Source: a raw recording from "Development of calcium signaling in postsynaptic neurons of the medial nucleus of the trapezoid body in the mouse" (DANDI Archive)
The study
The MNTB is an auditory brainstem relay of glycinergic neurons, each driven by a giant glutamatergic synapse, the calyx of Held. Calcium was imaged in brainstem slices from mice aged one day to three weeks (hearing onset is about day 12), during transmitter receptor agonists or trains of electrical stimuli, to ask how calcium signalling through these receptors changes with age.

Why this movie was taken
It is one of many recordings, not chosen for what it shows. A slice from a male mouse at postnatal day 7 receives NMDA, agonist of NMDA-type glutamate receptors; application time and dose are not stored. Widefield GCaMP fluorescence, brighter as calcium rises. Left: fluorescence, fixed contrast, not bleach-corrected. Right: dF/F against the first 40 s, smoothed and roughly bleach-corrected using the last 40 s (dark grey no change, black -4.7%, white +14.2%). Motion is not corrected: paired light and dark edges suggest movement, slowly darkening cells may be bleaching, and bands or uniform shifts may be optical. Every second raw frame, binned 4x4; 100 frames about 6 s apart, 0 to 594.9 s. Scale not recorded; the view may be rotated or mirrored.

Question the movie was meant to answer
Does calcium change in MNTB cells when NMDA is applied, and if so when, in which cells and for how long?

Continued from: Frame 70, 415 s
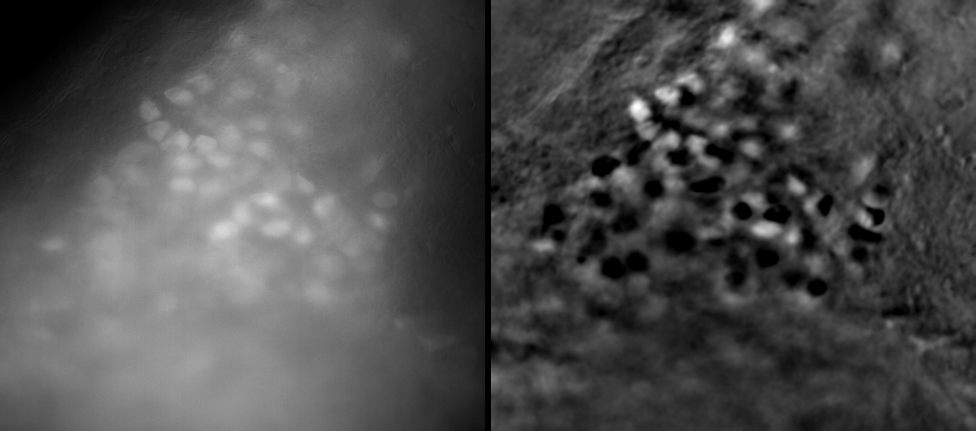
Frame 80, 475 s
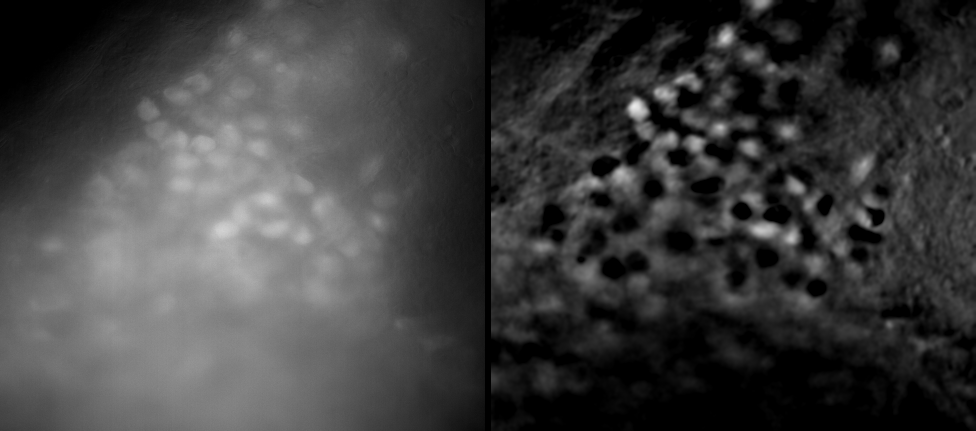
The MNTB neurons stay quiet after their NMDA response, with no second calcium rise through 475 s. Dark somata near the outer edge, in the centre and along the lower border keep nearly the same outlines. Most sit at the display floor, though, where further bleaching, defocus or calcium loss would not show. Their failure to recover fits lost focus and bleaching better than a brief undershoot after calcium clearance.

An elongated cell at the far end of the nucleus becomes gradually lighter and more distinct, while a light outer-edge soma looks more compact. The elongated cell has been gaining at a nearly constant pace since the first minute, long before the NMDA response, and did not follow the rise and fall of its neighbours. It is therefore almost certainly coming into focus rather than gaining calcium.

The abrupt darkening above and below the nucleus at 475 s is the optical banding returning, about as deep as at 403 s. It crosses cells and neuropil alike, so it is not a fall in calcium.

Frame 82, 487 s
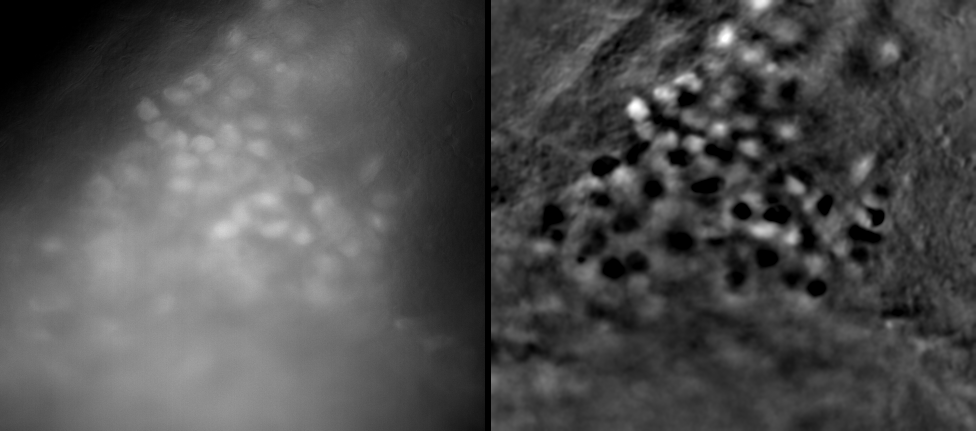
The MNTB neurons remain quiet through 487 s, with no second calcium rise. The lightening of tissue above and below the nucleus, nearly complete by 481 s, is the optical banding lifting; it crosses cells and neuropil together, so it does not report renewed calcium entry.

With the banding gone, the somata keep almost the same pattern. Cells in the centre, near the outer edge and along the lower border stay well below baseline, so the banding did not cause their darkness. Defocus or bleaching remains more likely than a lasting fall in resting calcium, though the display floor hides small changes. The elongated cell at the far end and the light edge somata show no step or decay here, which gives no support for new transients in them. If any NMDA remains, it is not driving a visible rise.

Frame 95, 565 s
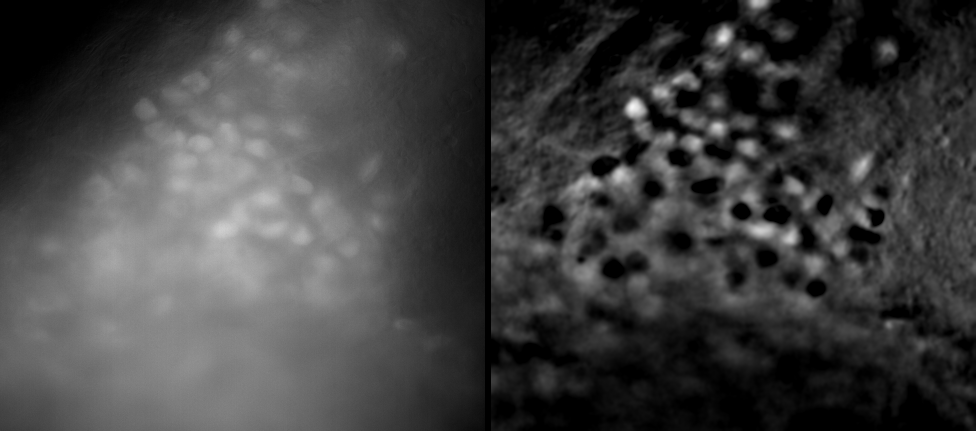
The MNTB neurons stay quiet through 565 s, more than five minutes after their broad calcium peak, with no second rise. From 487 to 553 s dark somata keep nearly the same outlines, but the nucleus is still sliding slowly and its focus still changing, so the stillness is not complete. A dark patch among the somata toward the upper end deepens steadily, from about 3% below baseline to about 4.4% by 547 s, and then sits at the display floor. It has no preceding peak of its own and marks the place of a soma that has drifted away, so displacement or defocus fits better than an NMDA response.

The steep darkening above and below the nucleus at 565 s is the optical banding returning, within the range of earlier bands; it spans cells and neuropil while the middle of the nucleus holds steady, so it is not calcium clearance.

The bleach correction relies on these last seconds, so the overall return toward baseline, including a slight upward creep here, is partly imposed. The absence of new transients is therefore firmer evidence than the final level, and a small residual calcium elevation shared by all cells could be hidden.

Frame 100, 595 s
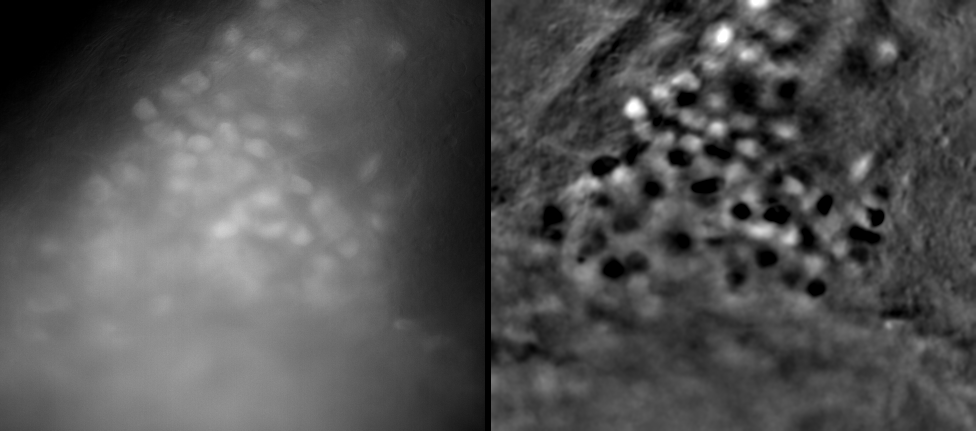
The MNTB neurons end the recording quiet, with no second calcium rise by 595 s. Light and dark somata keep almost the same outlines and contrast over these last seconds, so no new calcium entry is evident. Tissue above and below the nucleus lightens at 571 s, darkens at 583 to 589 s and lightens again at 595 s; these jumps cross cells and neuropil together, so they are optical banding. The dark patch toward the upper end appears to shrink and grow with the banding, but it stays near the display floor between bands.

Overall, the movie supports one broad calcium response that swept across the field. It began at 156 to 162 s in the tissue below the nucleus, reached half its height in the centre at about 180 s and in the tissue above at about 193 s, peaked at 180 to 192 s below, 198 to 210 s in most of the nucleus and 216 to 222 s at the upper end, and then faded in the same order over two to three minutes. NMDA receptor entry is the probable cause, but without the application time or a receptor blocker the link stays inferred. Persistent light and dark cells mostly reflect drift and changing focus, with bleaching, rather than lasting calcium changes.

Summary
MNTB principal neurons are glycinergic relay cells, each normally driven by a calyx of Held. Bath NMDA bypasses the calyx. Calcium can enter through NMDA receptors once depolarisation relieves magnesium block, probably helped by voltage-gated channels, and is then cleared by pumps, exchangers and mitochondria.

From 0 to about 150 s there was no coordinated rise, only drift, refocusing, fading and one small possible spontaneous transient in a lower-edge cell. Calcium then rose as a sweep: from 156 to 162 s in the tissue below the nucleus, through the nucleus by about 180 s (half-rise), and above it by about 193 s. Peaks came at 180 to 192 s below, 198 to 210 s in most of the nucleus and 216 to 222 s at the upper end. Recovery followed the same order. No second rise followed.

Focus and position changed throughout. The tissue slid by nearly half a soma width, many initially sharp somata blurred, and others came into focus. Nearly all the darkest late spots lie where bright cells began, so lost focus or displacement explains them better than low calcium.

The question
Mostly answered for the tissue, partly for single cells. Calcium probably rises in many MNTB neurons from about 160 s, by about 8% of the widefield signal in the nucleus, and falls back to baseline in the centre by about 330 s and at the upper end by roughly 360 to 415 s. Regions rise and fall out of step, so a lamp or bleaching artefact cannot explain it. Individual amplitudes, the fraction responding and the exact end point stay unreliable because of focus change, scattered light and a bleach correction tied to the last 40 s. The cause remains inferred here. Five other NMDA recordings in this dataset begin to rise at about 150 to 186 s, which supports a timed application. In two runs that also test the blocker AP5, a large response is followed by a much smaller one, but the drug order is not stored.

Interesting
1. The response crosses the field, about 18 soma widths in 30 s, and the tissue below leads the nucleus. Bath flow carrying NMDA across the slice is the simplest cause; a slower wave of depolarisation or shallower responding cells are alternatives. Other slices of the dataset also show an ordered onset. Confidence is high in the order, low in the cause. A dye in the NMDA solution, reversed flow, or tetrodotoxin would test it.

2. The tissue may swell. It stretches by under 1% as the nucleus peaks (180 to 240 s) after almost none in the minute before, and one other slice, stable beforehand, changes most as it responds. Sodium, chloride and water entry could do this, but drift began before the response and brightening can mimic movement, so confidence is low. Z-stacks with a volume dye, vehicle controls and an NMDA receptor blocker would test it.

3. Neurons seem to respond unequally. Some bright, sharp somata gain a fifth or more in contrast, while others gain no more than the surrounding haze. Surface damage, high resting calcium, GCaMP saturation or different receptor levels could explain this. Confidence is low to moderate, because defocus can hide rises. Motion-corrected two-photon imaging with a ratiometric indicator and a viability dye would help.

